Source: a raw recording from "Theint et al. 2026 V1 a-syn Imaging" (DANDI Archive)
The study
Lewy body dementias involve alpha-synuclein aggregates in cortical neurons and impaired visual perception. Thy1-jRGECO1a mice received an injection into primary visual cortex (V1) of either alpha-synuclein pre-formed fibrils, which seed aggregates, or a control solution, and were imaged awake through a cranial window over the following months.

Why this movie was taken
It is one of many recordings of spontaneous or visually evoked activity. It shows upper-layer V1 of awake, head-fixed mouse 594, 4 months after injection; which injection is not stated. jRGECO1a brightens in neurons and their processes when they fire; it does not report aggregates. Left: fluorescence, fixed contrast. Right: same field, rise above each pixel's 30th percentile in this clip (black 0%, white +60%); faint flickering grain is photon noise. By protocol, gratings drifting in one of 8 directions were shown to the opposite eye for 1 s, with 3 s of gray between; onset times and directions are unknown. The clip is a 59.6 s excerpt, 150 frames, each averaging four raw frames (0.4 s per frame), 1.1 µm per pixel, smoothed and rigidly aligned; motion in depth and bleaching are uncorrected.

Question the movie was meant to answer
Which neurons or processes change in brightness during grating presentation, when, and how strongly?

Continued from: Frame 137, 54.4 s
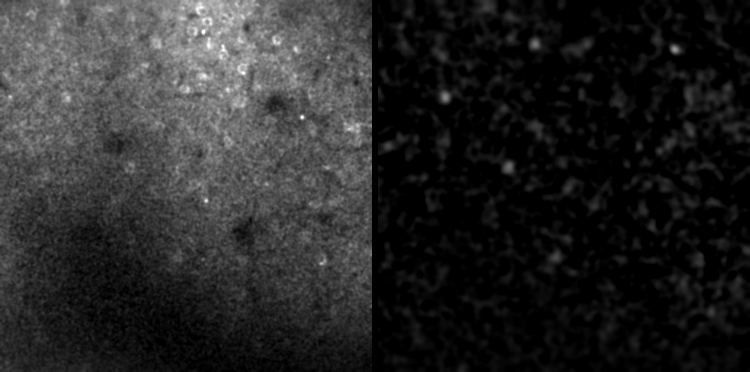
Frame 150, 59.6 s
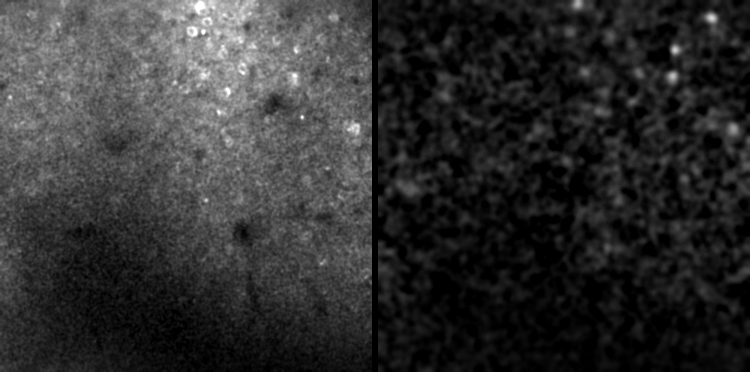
The network runs through two shared swells separated by near silence, and some neurons fire again about 3.6 s apart. Neuropil rises widely to a peak at 55.6 s, when a right-side neuron reaches the display limit. It then contracts toward the lower right at 56.0 s, as a neuron near the upper-right corner bursts. At 56.8 s firing is probably low, because signal is minimal while cluster rings stay visible.

Two left-hand cells from 54.4 s respond again at 57.6–58.0 s, beside two strong neighbours above the upper gap, before neuropil rises broadly at 58.8 s. Of these neighbours, one fades and recovers by 59.6 s as the other peaks again at 58.8 s and drops out, so they do not simply follow a common drive. The corner neuron also returns at 59.6 s. Such repeats suggest broad tuning or recurring behavioural state.

An upper-right cell stays raised even through the lull; it has been visible since the depth change near 46 s, so altered focus explains it better than sustained firing. The right-margin neuron fires at 58.4 s, just before the last swell. Swells peaking at 55.6 s and near 59.6 s are about 4 s apart, but diffuse signal in the dim region leaves movement or arousal possible, and visual locking unproven.

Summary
When V1 neurons spike, calcium brightens jRGECO1a in their cell bodies, while neuropil pools activity across many unresolved processes. Over this minute the network alternated lulls with shared neuropil swells, from about 11% below to 13% above baseline, during which small, changing groups of neurons fired strongly.

The strongest swells came early, at 2.0 and 3.2 s. Lulls at 1.2, 5.6 and 9.6 s suggested a 4 s cycle, but drive then stayed raised from 15.6 to 19.6 s, and swells at 29.2, 30.4, 32.4 and 33.6 s came too close together for it.

Most bursts lasted about a second or less and passed between cells. Their falls fit the sensor, whose half-decay in Thy1-jRGECO1a V1 is 0.1–0.2 s (PMC6181368). One neuron on the cluster's left side fired repeatedly (6.0, 10.4–12.0, 15.2, 23.2–24.8, 35.6–37.2 and 43.2–44.4 s), its ring filling while neighbours kept theirs. In lulls such as 9.6, 12.8 and 20.0 s the rings and static bright spots kept their contrast, so quieting is mostly real. A lasting depth change began near 45.6 s, so later brightness is not directly comparable.

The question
The movie answers this partly. It shows which cells brighten, when, and roughly how strongly. The left-side cluster cell, neurons around the upper vessel-like gap (2.8, 7.6 and 33.6 s), an upper-left neuron (21.2 s) and a cell below the cluster (28.4 s) reach or approach the display's 60% limit. Neuropil rises are weaker but broader.

It cannot show which responses the gratings evoked, because onset times and directions are unknown. A 4 s cycle accounts for about 12% of the field's fluctuation here, close to chance, against about 42% in this mouse's grating recording a month earlier and 2% in two black-screen recordings. Gratings may therefore contribute weakly. Black-screen recordings also show lulls of similar depth, so these need no grating; arousal is a likely alternative, and in mouse V1 stimulus-independent neuropil fluctuations are known to be coherent across the cortical surface (PMC5519560). Orientation tuning cannot be measured, and one mouse with an unstated injection says nothing about alpha-synuclein's effect.

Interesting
1. The left-side cluster cell bursts more often than its neighbours, sometimes when neuropil is low (35.6 and 43.6 s), though both bursts follow a brief swell. Its correlation with neuropil (0.20) is typical of cells in this field, so frequent firing, not unusual independence, sets it apart. Broad tuning or high excitability are guesses. Longer recordings with known stimuli, running and pupil size would test this.

2. Neighbouring neurons sometimes fire in turn (10.4–11.2, 14.0–14.8 and 57.6–59.6 s), yet over the whole clip close neighbours are not anticorrelated on average, and the lower-right cluster pair tends to fire together. Shared input with different latencies is more likely than mutual suppression, with low confidence at 0.4 s per frame. Faster imaging with known stimuli would resolve the order.

3. A few compact spots, such as those just below the upper gap and above the lower one, stay bright from 0.0 to 59.6 s without a matching activity signal. They could be lipofuscin or unresponsive sensor trapped in lysosomes, which is known for jRGECO1a in mouse V1 (PMC4846379). Their constancy is fairly clear, their identity uncertain. Spectral imaging and lysosomal (LAMP1) staining would test it, comparing fibril-injected mice with controls.

